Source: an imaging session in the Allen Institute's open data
# VIP cells whose answer to a missing picture grows over an hour

VIP interneurons in the visual cortex are known for responding when an expected picture fails to appear. In this mouse they barely did so at first. For fifteen minutes, eleven VIP cells sat almost silent under a stream of familiar pictures, and most missing pictures drew nothing from them. By the second half of the hour the same event produced a response about seven times larger. The pictures were the same, and the mouse was performing about as well as before. When the pictures finally stopped, the cells became more active than in any minute of the task, with no change in running or pupil size.

The simplest reading is that pictures hold these cells down, that an omission gives them time to escape, and that a slow change over tens of minutes sets how readily they do. The evidence comes from one session in one mouse, and the mechanisms proposed below are inferences.

## The circuit and the experiment

VIP cells are inhibitory neurons named for the vasoactive intestinal peptide they make. Other work shows that they mainly inhibit somatostatin interneurons, which inhibit the excitatory pyramidal cells. Active VIP cells can therefore lift inhibition from the local circuit. Somatostatin cells inhibit VIP cells in return, and strong visual contrast favours the somatostatin side (Millman and colleagues, 2020). VIP cells also become active during running and receive acetylcholine from the basal forebrain (see Fu and colleagues, 2015). Vision and internal state can thus pull them in opposite directions.

The cells here lay 175 micrometres deep, in layer 2/3 of the primary visual cortex of a male mouse nearly six months old. One or two may be branches rather than cell bodies. They carried the calcium indicator GCaMP6f and were imaged 31 times a second. Activity is given as the percentage by which fluorescence exceeded its resting level, averaged over all eleven cells unless stated otherwise. That level includes much background, so the percentages are underestimates, especially in dim cells.

For an hour, one of eight natural pictures flashed for 0.25 seconds, followed by 0.5 seconds of grey, over and over. The mouse earned water by licking when the picture changed. On 153 occasions a flash was left out. Five minutes of plain grey came before and after the task, and ten showings of a 30-second film closed the session. The mouse had seen these pictures in 26 earlier sessions, but omissions in only two.

It caught 87 of 117 changes, though it guessed a great deal. It began a bout of licking about every 4.7 seconds and licked on 12 of 19 trials in which nothing changed. It also moved little, averaging about 1 cm/s on its running disc.

## 1. Pictures hold the cells down

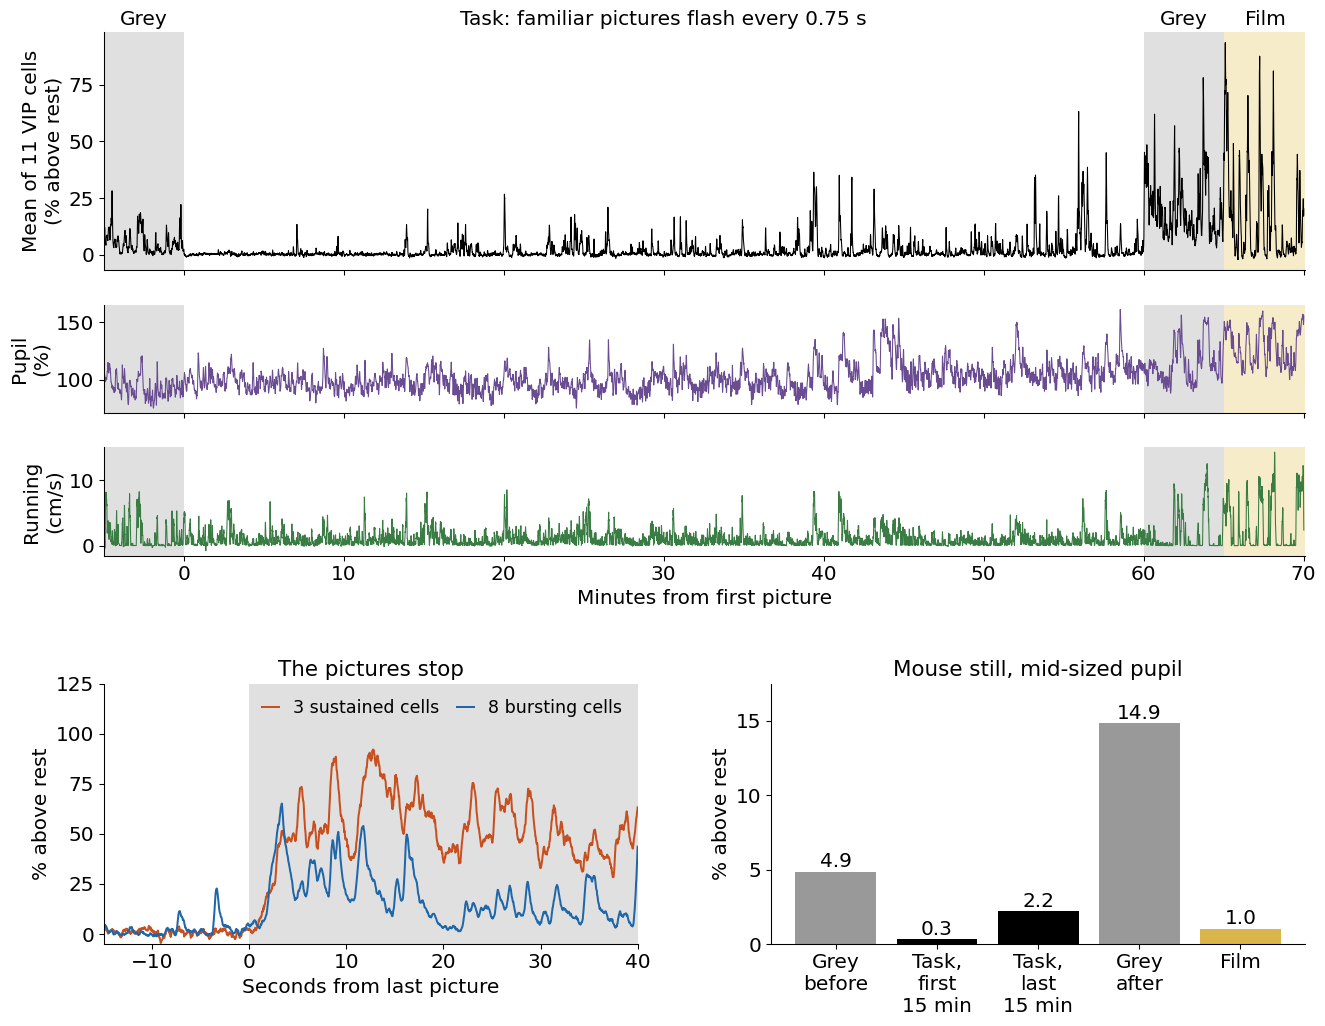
The figure shows the whole session, with the end of the task enlarged at lower left. On the opening grey screen the cells were moderately active, at 5% above rest. Within about three seconds of the first picture they fell to rest, even though the pupil widened.

The end of the task reversed this. Activity climbed slowly for nearly two seconds after the last picture, then steeply, reaching about 60% at a little over three seconds. It averaged 26% in the first minute of grey, against 2.3% in the last minute of the task, and all eleven cells rose. The busiest minute of the whole task had reached only 15%. In the fifth minute of grey the cells still averaged 14%.

Across those two adjoining minutes the mouse's pupil diameter differed by less than 1%, and its speed went from 1.1 to 0.9 cm/s. Licks fell from 105 to 20 as the water ended, but pauses in licking during the task brought no such rise. This transition happened only once, but it separates the screen from the animal's measured arousal unusually well.

The probable cause is inhibition recruited by the pictures. Somatostatin cells are the natural candidate, since in layer 4 they respond more strongly as a stimulus becomes familiar (Hayden and colleagues, 2021). They were not recorded here, and a loss of excitation during the pictures would look the same.

## 2. The omission response grows sevenfold within the hour

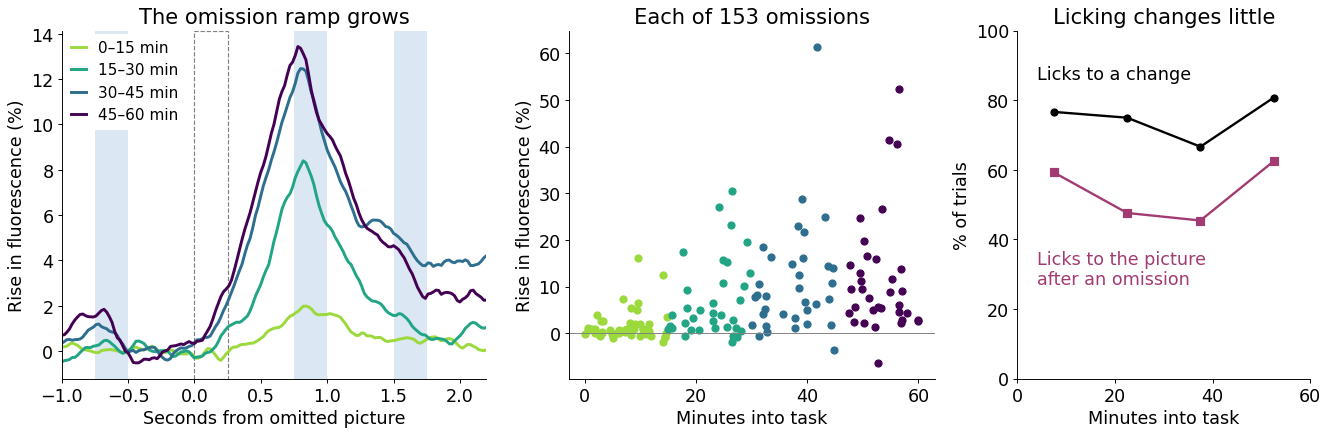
In the left panel, blue bands mark pictures and the dashed box marks the missing one. Averaged over the session, the cells did what VIP cells usually do with familiar pictures (Garrett and colleagues, 2020). Ten of the eleven ramped up through the lengthened gap, by about 7% for the population, compared with 0.1% when the picture came on time. The rise became visible about 0.2 seconds after the picture was due. It ended only about 0.06 seconds after the next picture arrived.

That average hides a large change. In successive quarters of the hour the response measured 1.6%, 7.0%, 10.8% and 11.7%. The last quarter exceeded the first about sevenfold, with a 95% interval of roughly 4 to 16. Only 14% of omissions in the first quarter produced a clear response, meaning one larger than 95% of the session's fluctuations after ordinary flashes. In the last quarter 76% did. All ten responsive cells gained, and the rank correlation between response size and elapsed time was 0.55.

Measured arousal does not account for this. The pupil did widen by about 9% over the hour. But among omissions with a mid-sized pupil and little movement, the response still grew from 1.1% to 12.6%. Nor had the mouse given up: it caught 77% of changes in the first quarter and 81% in the last, though it also guessed somewhat more.

An optical explanation is also unlikely, although drift in focus was not measured. Cells whose resting brightness fell gained along with cells whose brightness rose, and the growth remained with the glow of the surrounding tissue fully removed. The cells were capable of large signals from the outset, reaching 70% in the first seconds of the recording. The indicator does under-report sparse firing, however, so spike rates may have changed by less than sevenfold.

One might think the circuit was learning to expect the pictures. Against that, the growth was not confined to omissions. Bursts in ordinary gaps between pictures numbered 3, 32, 35 and 53 in the four quarters. On plain grey, with the mouse still and its pupil mid-sized, activity was three times higher after the task than before it, 14.9% against 4.9%, though some of that could be a rebound from the pictures. The cells seem to have become easier to activate in general.

The cause is a guess. Inhibition onto VIP cells may weaken after thousands of flashes. Alternatively, a slow change in neuromodulation, perhaps as thirst eased, may raise their excitability. Time, water drunk and pictures seen all rose together, so this session cannot separate them.

## 3. Bursts also occur when nothing is missing

Single omissions were far less regular than the smooth average suggests. The largest fifth of the responses supplied 65% of the total. These took the form of bursts shared among cells. A burst here means a rise of at least 8% within 0.4 seconds, averaged over the eight "bursting" cells described below.

The task contained 172 bursts. Omissions strongly favoured them: 49 bursts, or 28%, fell in the 5% of the time that followed a missing picture. Yet most bursts came during the normal rhythm, and they kept to its gaps. Of these 123, 84 rose in the last quarter of a second before a picture and only 7 while a picture was on the screen. An even spread would have put 41 in each. Bursts showed no link to rapid eye movements.

An ordinary burst typically raised five of the eleven cells by more than 5%, and an omission burst six, where independent cells would give two. Ordinary bursts were about 70% as large. Bursts continued on the final grey screen at about eleven a minute, for minutes after any picture was due.

These cells therefore need no violated prediction to burst together. Each picture probably resets them, and the chance of a burst then climbs until the next picture arrives. Consistent with this, fluorescence turned downward about 0.07 seconds after an ordinary picture appeared, just as it did after the picture that ended an omission. Spike recordings in the same task likewise found that visual cortical firing ramps straight through an omission, with no break at the expected moment (Nitzan and Buzsáki, 2025). Because the rhythm never varied here, a contribution from learned timing remains possible.

## 4. Some pictures seem to hold the cells less firmly

During ordinary repeats, six of the pictures kept the population between 0.7% and 1.3% above rest. The other two allowed 3.0% and 3.4%, a spread unlikely to be chance (p = 0.03). Those two occupied a quarter of the task but accompanied 49% of the bursts in ordinary gaps. All eleven cells were more active with them, while pupil size and running speed were nearly the same as with the other six. Neither stood out throughout, however. One led for the first three quarters of the hour, and the other mainly in the last seven minutes.

Omissions within runs of these two pictures gave responses of about 11%, against 5% for the rest. The order was the same in every quarter, and the slow growth occurred with both sets. But the two were singled out for their high activity, and allowing for that choice leaves the difference only suggestive (p = 0.06).

So the size of an omission response may depend partly on what was just seen. A plausible explanation is that some pictures place less contrast on the part of the visual field this patch of cortex serves, and so recruit less inhibition. The pictures themselves were not available to test this.

## 5. Three cells follow arousal closely while eight burst

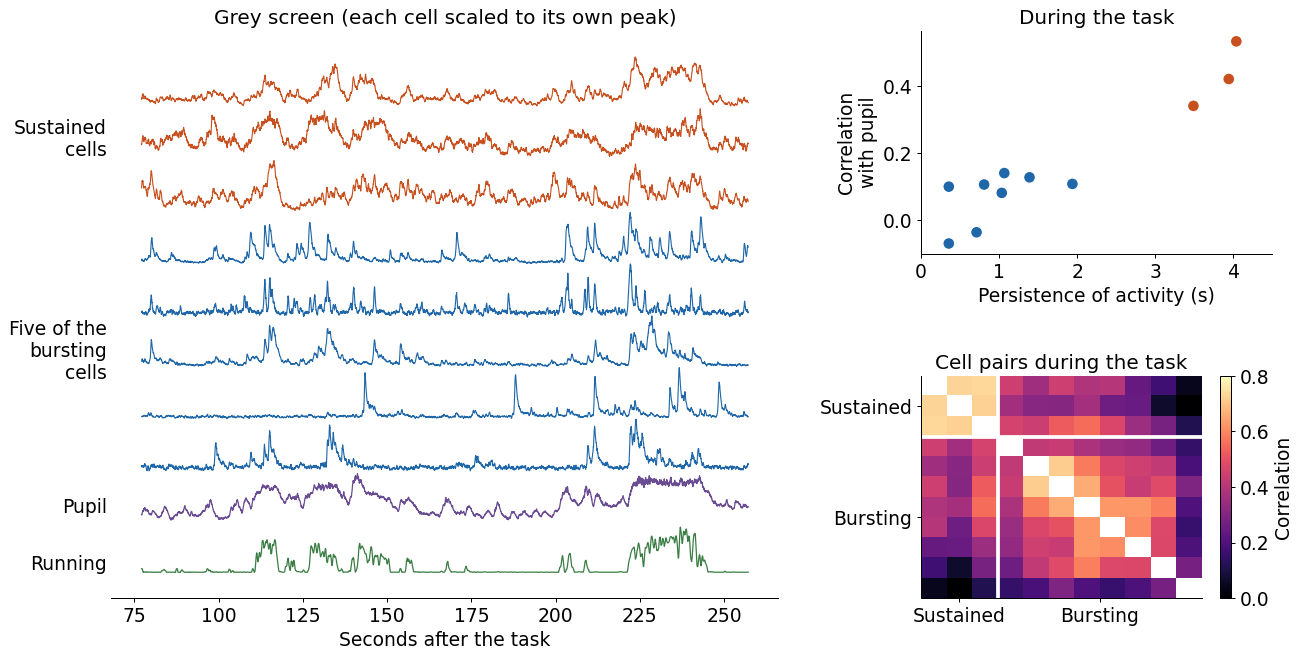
The cells did not all escape in the same way. Three sustained cells rose and fell over seconds. On the final grey screen they stayed more than 10% above rest for 96–97% of the time. The other eight produced brief bursts and spent between 4% and 69% of the time at that level. During the task, the persistence of activity, meaning the delay at which a cell's signal loses half its correlation with itself, was 3.5 to 4.0 seconds in the sustained cells. In the bursting cells it was 0.4 to 1.9 seconds, with noise shortening the lowest values.

The sustained cells tracked the animal's state through the task. Their correlations with pupil diameter were 0.34 to 0.54, and with running 0.39 to 0.44. No bursting cell exceeded 0.14 for pupil or 0.18 for running. The three correlated with one another at 0.73, and with the other cells at 0.32. Their mutual correlation was still 0.62 after allowing for pupil and running, which points to a shared input that those measures only partly capture. The same trio emerged in each half of the task, and its members were not neighbours.

The three largest omission responses all belonged to bursting cells. Unexpectedly, that group responded somewhat more when the pupil was small for that stage of the session (rank correlation −0.27). The sustained cells showed no such relation. Yet the difference in sensitivity to running was one of degree. The task's brief runs raised the sustained cells by 14–25%, and also raised six of the eight bursting cells, by 1–11%.

Molecular subtypes of cortical interneurons are known to differ in their dependence on state and in their acetylcholine receptors (Bugeon and colleagues, 2022). The sustained cells might be a subtype with stronger cholinergic drive. But eleven cells cannot establish two classes, and differences in calcium handling could contribute to their time courses. The split also blurred after the task, when long runs recruited both groups.

## 6. Reward widens the pupil but does not excite the cells

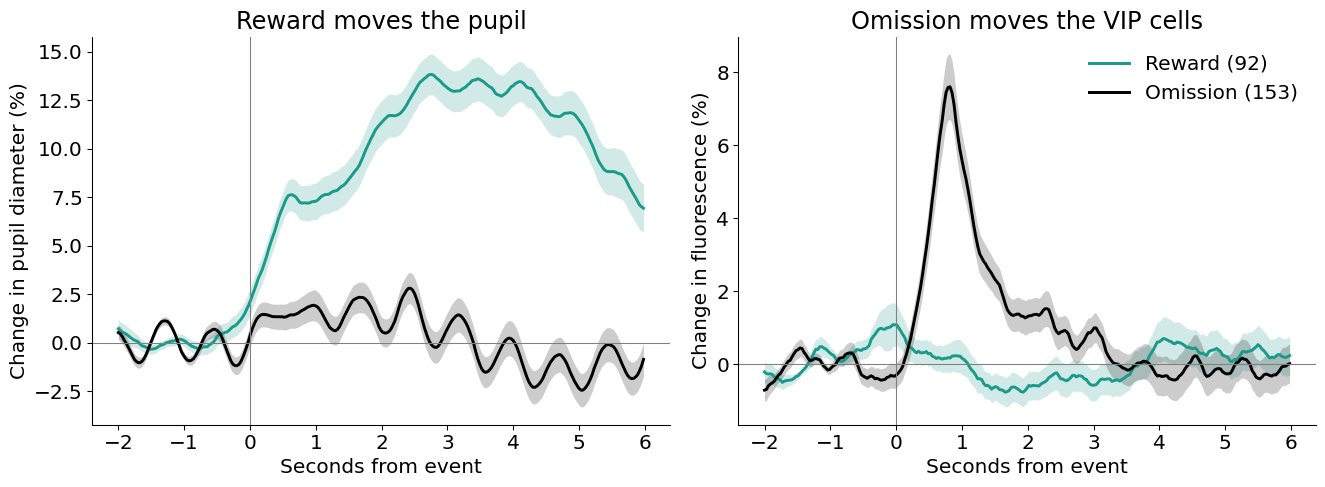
Each of the 92 rewards was followed by drinking, and on average the pupil widened by 13% two to four seconds later. The VIP population changed by −0.1% over the four seconds after reward, with a standard error of 0.4%. It stayed flat in the second half of the task, when omission responses were large. Four cells shifted reliably, three of them downward, but all by less than 2%. Licking moved the brain enough to produce shifts of that size. Omissions gave the opposite combination: a strong cellular response and a pupil change of 1–2%.

Suppression would be hard to see in cells already near rest, and there was a hint of it. After the first quarter, omissions within six seconds of a reward drew 6%, against 11% for the others.

This contrasts with the finding that reward activates most VIP cells across the cortex, including visual cortex, in mice learning an auditory task (Szadai and colleagues, 2022). Here the reward was long familiar, and pictures kept flashing during drinking. Either difference could remove or mask the response.

The cells also said little about the mouse's decisions. A changed picture added only 0.6% over a repeated one, within the noise, and neither that response nor the activity just before it reliably distinguished hits from misses.

The mouse did react to omissions. When not already licking, it began at 48% of the pictures that followed one, against 18% of ordinary repeats. But the size of the VIP ramp did not predict those licks (p = 0.4). Among omissions that were themselves free of licking, the mouse licked at the next picture 59% of the time in the first quarter and 63% in the last. Over the same trials the VIP response grew from 0.4% to 13%. A large ramp in these cells was evidently unnecessary for the behaviour.

## 7. During the film, running overcomes the suppression

The film offers a check on whether vision or the task keeps the cells quiet, since it brought no rewards and the mouse never licked. With the mouse still and its pupil mid-sized, the cells sat at 1.0% during the film. In the same state during the last hundred seconds of grey they had been at 12%. Visual stimulation without any task therefore seems enough to silence them, although the film supplied only 52 seconds in that state.

When the mouse ran, and its pupil opened wide, the cells reached 34% during the film. That is nearly the same as the 36% reached while running on grey. Population activity followed the pupil closely, with a correlation of 0.67, and followed the film's content only weakly. A cell's responses to different showings correlated at 0.10 on average, which was above chance, and at about 0.25 in the two most reliable cells.

Running came with far less activity early in the session. At similar speeds of 5 to 6 cm/s, the sustained cells reached 23% on the opening grey screen, 4% in the first quarter of the task and 43% in the last. Each figure rests on about half a minute of running or less, and the late runs came with a pupil a fifth wider, so that gain may reflect arousal.

## What the circuit appears to do

These VIP cells behave as if they weigh an internal drive against inhibition set by the visual scene. With a picture on the screen and the mouse at rest, inhibition wins. A longer gap, a vigorous run or perhaps a less effective picture lets the cells through, some in bursts and some in sustained waves. If they act on their usual targets, they loosen somatostatin inhibition when visual input has been weak or absent, and so may prepare the cortex for whatever comes next.

The particular lesson of this session is how far that balance can move while performance changes little. The same cells would be called nearly unresponsive to omissions in the first quarter of an hour and strongly responsive in the last. Whether that slow change is typical of VIP cells, or peculiar to this restless licker on this day, needs other mice to settle.

